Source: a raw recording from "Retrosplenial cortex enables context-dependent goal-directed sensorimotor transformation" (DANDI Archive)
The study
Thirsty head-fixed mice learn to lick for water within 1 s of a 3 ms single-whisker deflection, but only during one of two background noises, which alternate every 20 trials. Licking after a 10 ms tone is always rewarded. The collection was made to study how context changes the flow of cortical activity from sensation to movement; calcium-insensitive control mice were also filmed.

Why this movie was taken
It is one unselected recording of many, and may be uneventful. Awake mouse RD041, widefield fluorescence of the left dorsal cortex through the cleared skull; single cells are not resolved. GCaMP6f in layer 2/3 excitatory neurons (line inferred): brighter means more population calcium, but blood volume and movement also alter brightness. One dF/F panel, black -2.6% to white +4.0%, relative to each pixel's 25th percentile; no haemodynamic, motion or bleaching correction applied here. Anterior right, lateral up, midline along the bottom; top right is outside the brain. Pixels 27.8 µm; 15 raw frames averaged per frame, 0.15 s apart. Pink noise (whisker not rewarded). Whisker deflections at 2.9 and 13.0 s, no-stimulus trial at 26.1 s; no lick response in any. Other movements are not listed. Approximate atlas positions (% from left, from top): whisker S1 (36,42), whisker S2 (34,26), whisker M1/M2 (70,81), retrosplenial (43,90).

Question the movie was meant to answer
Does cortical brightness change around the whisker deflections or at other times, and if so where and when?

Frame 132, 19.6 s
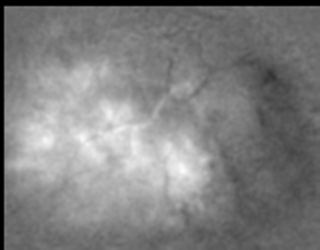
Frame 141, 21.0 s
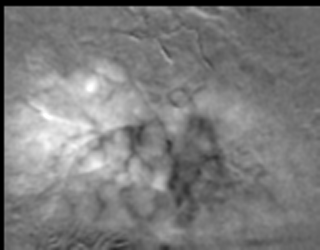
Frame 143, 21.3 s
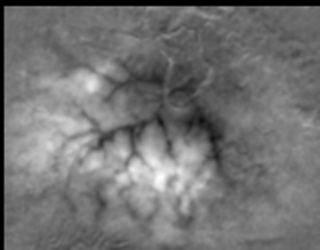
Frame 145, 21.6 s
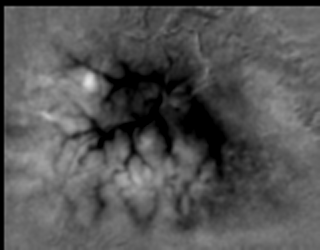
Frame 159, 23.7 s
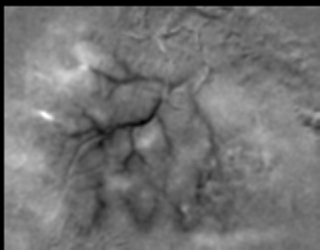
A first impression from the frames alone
Vessel darkening starts near the active limb cortex, then appears upstream and in a sister branch. Frames: at 20.4 s the trunk is still bright. By 21.0 s the anterior trunk and medial branches over limb S1 are dark, while a posterior branch is still bright. By 21.3 s more of the trunk and the start of the lateral branch are dark. By 21.6-22.1 s the deepest low lies over face S1, whisker S1 and the lateral branch, not over limb S1, where the calcium burst was strongest. Knowledge: arteriolar dilation can conduct upstream along endothelium and so reach branches away from the active tissue. Inference: the face and whisker low may be borrowed blood volume from a shared arterial trunk and not a sign of local neural activity. The notes attribute the low to blood inflow but do not explain this mismatch in place and order.

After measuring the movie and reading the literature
Once, limb-area artery branches darkened before a neighbour
After one of four activity bursts measured in one mouse, surface arteries darkened first in small branches by the active limb area and about a third to half a second later in a neighbouring branch; the full order did not recur in that mouse's other three bursts or in one burst from each of two other mice, and the cause is untested.

What counts against the claim comes first. The full medial-then-sister order appears in 1 of 4 measured bursts of this mouse, and in neither of two bursts measured in other mice (RD045, GFP). Darkening time did not follow path distance (rho 0.41, p 0.21) but did follow local calcium amplitude (rho -0.68, p 0.02; 11 non-independent segments). Diameter, flow, 530 nm reflectance and registered full-rate frames, which conduction would need, are not available.

What is seen: a strong limb and posterior burst near 20 s, with brain movement, is followed by darkening of a branching pial tree. A GFP mouse shows similar vascular darkening, so blood volume is the likely source. In local contrast, before display clipping, medial twigs over limb S1 reach half-darkening at frames 139.0-140.0 and the lateral sister branch at 142.1-142.2, a lag of 0.3-0.5 s. Frames with less motion keep this order, and bright surroundings do not explain it. Averaging to 0.15 s limits precision but should not create the lag.

Other parts of the reader's sequence fail or are unresolved. The posterior branch looks bright at 21.0 s only because tissue around it is bright; its contrast has already fallen. The trunk's timing overlaps both neighbours. The two sister halves darken together, so no travel is resolved there, and the anterior branch is early though remote. Absolute darkening gives a mixed order. The low over face, jaw and whisker S1 is real on screen (over 3% against 1.8% over limb), but clipping and renewed limb calcium distort it.

In the same mouse's other movie, one medial segment leads the nearer sister half in 3 of 3 bursts, 2 of 3 beyond the bootstrap interval. Other medial segments tie with or follow the sister branch, and at quarter-maximum in event 3 the sister leads. RD045 was lateral-first, with some motion-affected pixels, and GFP simultaneous.

I put conduction from the limb twigs at 40%, local coupling on each branch at 35% and event-dependent movement or arousal dilation at 25%. Borrowed blood volume is untested.

Spread of dilation from active cortex to upstream pial arteries in awake mice is established; the nearest paper opened is PMC12337775. The source paper, in the passages read, does not treat it. What remains is a caution for this movie: its decreases over face and whisker cortex should not be read as neural suppression without haemodynamic correction.

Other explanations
(1) Local coupling on each branch, about 35%: sister flanks peak at 138-140 with 0.6-0.7, medial flanks at 135 with 1.6-1.7, matching part of the reader's own refutation criterion. Against: calcium-peak time (rho 0.47, p 0.15) and centroid (rho 0.04) do not predict order; anterior segment ant_a is early with calcium of only 0.28; face and jaw lows are deep with little calcium, subject to clipping.
(2) Arousal- or movement-driven dilation of the whole tree, order varying by event, about 25% as main cause: RD045 lateral 154.1, medial 154.8 (includes motion-affected edge pixels); GFP medial 35.1, mid 34.9, lateral 35.0; RD041 event 2 sister_a 75.3 before med2 76.0 and posterior_b 76.8. In events 2 and 3 dip depth follows local signal peak (rho 0.80, 0.84), in the main burst only 0.23.
(3) Motion adds edges but does not explain the order at 136, 142 and 144. (4) Saturation and bleaching do not set the onsets; clipping does affect dip depth.

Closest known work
Nearest: PMC12337775 (opened). Same: awake mice, widefield GCaMP plus 530 nm, dilation starts near active cortex and spreads along pial arteries, >1 mm, ~4 mm/s, gap-junction dependent. Differs: controlled focal stimuli and a haemoglobin signal; here one spontaneous burst seen as shadow in GCaMP fluorescence. PMC7481125 (opened): whisker stimulus, retrograde pial dilation 1.15 mm/s, HbT ~1.6 mm/s; no sister-branch test in passages read. PMC12119086, PMC8270975, PMC7935492, PMC6286957: abstracts only. Left as new: at most the sister-branch shadow in an uncorrected calcium movie, from one burst, cause untested.

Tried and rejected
Measurements against the reading, all from a check unless stated. RD041 other movie, event 1: med1 29.7, med2 31.0, med3 31.3 versus sister 31.1 and 30.4. Event 2: med1 74.8, med3 75.1, med2 76.0 versus sister 75.3 and 76.1; med1 interval overlaps sister_a. Event 3: med1 176.1, med3 176.5, med2 176.9 versus sister 177.2 and 176.2; at quarter-maximum both sister halves (175.4, 173.6) precede med1 (175.6). Early main burst: limb peak 2.7 versus 2.9 but half the time integral (1.5 versus 2.8); contrasts at most 0.55 deep, mixed order (sister_b 72.1 before med1 72.7 and med2 74.8), treated as unreliable and not counted. Absolute darkening order is mixed. GFP point ROIs too noisy to order.
Rejected causes of the main-burst order: motion; calcium shading, since at frame 70 medial contrast was -0.06 to -0.14 with flank up 1.8-2.0, against -0.8 at frame 138.
Data treatment: 15-frame averaging gives 0.15 s bins, so a 2-3 bin lag is resolved but a speed is not precise. Per-pixel 25th-percentile subtraction is constant in time and cannot reorder onsets. Skull scatter and smoothing blur vessel and flank. Ending the window at 144, while vessels still darken, tends to make late segments look earlier, so it should not create the lag. The 30 s excerpt limits the number of bursts.

